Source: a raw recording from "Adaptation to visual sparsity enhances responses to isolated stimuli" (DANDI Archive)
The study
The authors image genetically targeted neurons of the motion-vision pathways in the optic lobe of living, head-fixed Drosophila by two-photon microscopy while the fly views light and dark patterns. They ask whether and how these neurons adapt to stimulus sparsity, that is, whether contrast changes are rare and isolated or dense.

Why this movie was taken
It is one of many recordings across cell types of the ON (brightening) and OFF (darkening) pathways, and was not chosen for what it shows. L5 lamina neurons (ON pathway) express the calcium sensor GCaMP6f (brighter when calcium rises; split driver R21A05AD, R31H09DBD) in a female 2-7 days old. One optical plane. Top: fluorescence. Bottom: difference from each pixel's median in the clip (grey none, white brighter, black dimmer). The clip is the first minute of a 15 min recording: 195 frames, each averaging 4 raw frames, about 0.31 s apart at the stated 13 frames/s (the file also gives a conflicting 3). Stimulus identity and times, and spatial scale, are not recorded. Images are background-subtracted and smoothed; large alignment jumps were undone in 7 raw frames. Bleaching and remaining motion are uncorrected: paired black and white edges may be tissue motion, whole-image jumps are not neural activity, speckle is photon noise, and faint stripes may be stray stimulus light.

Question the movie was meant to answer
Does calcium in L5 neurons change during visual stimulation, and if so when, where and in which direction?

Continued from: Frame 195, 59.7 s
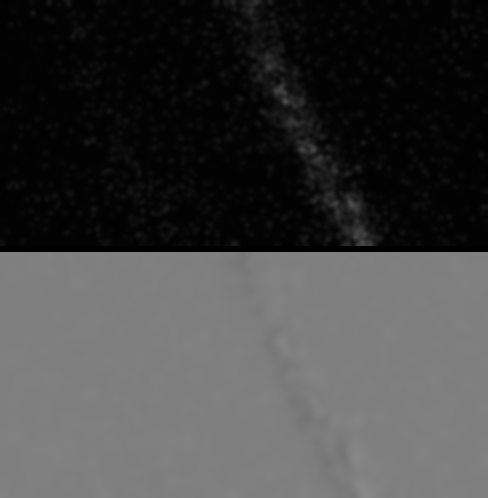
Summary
L5 neurons tile the visual field, one per column, so their medulla terminals form a sheet in which position reflects visual space. Photoreceptors do not contact L5 directly (PMC5991427). Other work suggests that brightening hyperpolarises L1, reducing inhibitory glutamate release and letting L5 depolarise and admit calcium.

GCaMP6f began low, with a mild early rise, largest in the lowest columns near 1.5 s. From about 3.7 to 17 s, all imaged columns rose and fell together in seven cycles about 2 s apart (peaks at 4.0, 5.8, 8.0, 10.2, 12.0, 14.2 and 16.3 s), with little loss of height. Calcium fell while stray-light noise, probably a sign of the stimulus, persisted, so responses were transient. The rhythm stopped by 18.5 s.

From 24.0 s, responses were local or swept along the layer in about a second: downward at 27–28 s, upward at 38–39 s, mainly upward from the middle at 45.5–46.8 s, and downward at 55.7–56.9 s. These probably reflect patterns crossing neighbouring receptive fields. Calcium returned to rest between responses and by 58.2 s.

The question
Partly answered. L5 calcium clearly changes, and the clear responses are increases: throughout the layer during 3.7–17 s (12.6 s frame), then in groups or travelling sequences from 24.0 s (28.6 and 45.5 s). Declines mostly return it to rest; the slight deficits at 0.0 and 59.7 s do not establish active suppression, because the median, bleaching and motion contribute. Stray light cannot explain responses confined to some columns or moving in opposite directions. A first-minute L5 recording from another fly shows seven cycles followed by sweeps near 28, 39, 47 and 56 s in the same order of directions, with background noise rising and falling at nearly the same times. An Mi1 recording from a third fly keeps a similar schedule. The activity is therefore very probably locked to a shared stimulus, although the stimulus itself is not recorded. The movie cannot show whether brightening causes each rise, or whether sparsity changes the response.

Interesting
1. A faint parallel band responds weakly to whole-layer cycles, at roughly a third to a half of its strength in the waves, while the main layer peaks similarly in both. Its timing follows columns higher up the main layer, as oblique columns would give, and the other L5 flies show a similar band. It is probably another L5 arbor layer, perhaps more suppressed by wide-field stimulation. Its identity is likely; the difference is uncertain, because display clipping, focus and noise could bias it. Image both layers with an anatomical marker during spot and full-field flashes.

2. The lowest columns respond separately before the downward waves (24.0 and 52.6 s), after the upward waves (40.3 and 47.4 s) and once just before an upward wave (36.3–37.8 s). Stimulus layout is the likeliest cause; direction-dependent interaction between columns is possible. Confidence is low. Map receptive fields, then sweep identical edges both ways.

3. Calcium declines while light apparently continues, repeatedly between 4 and 17 s. Returning L1 inhibition, lateral inhibition or calcium-channel inactivation could cause this. The decline is well supported, its cause unknown. Use logged light steps of varied duration and size, with L1 glutamate imaging. Removing glutamate-gated chloride channels from L5 alone may not settle it: Mi1 and Tm3 keep ON responses after such cell-type-specific loss, and GABA receptors contribute too (PMC6845231).

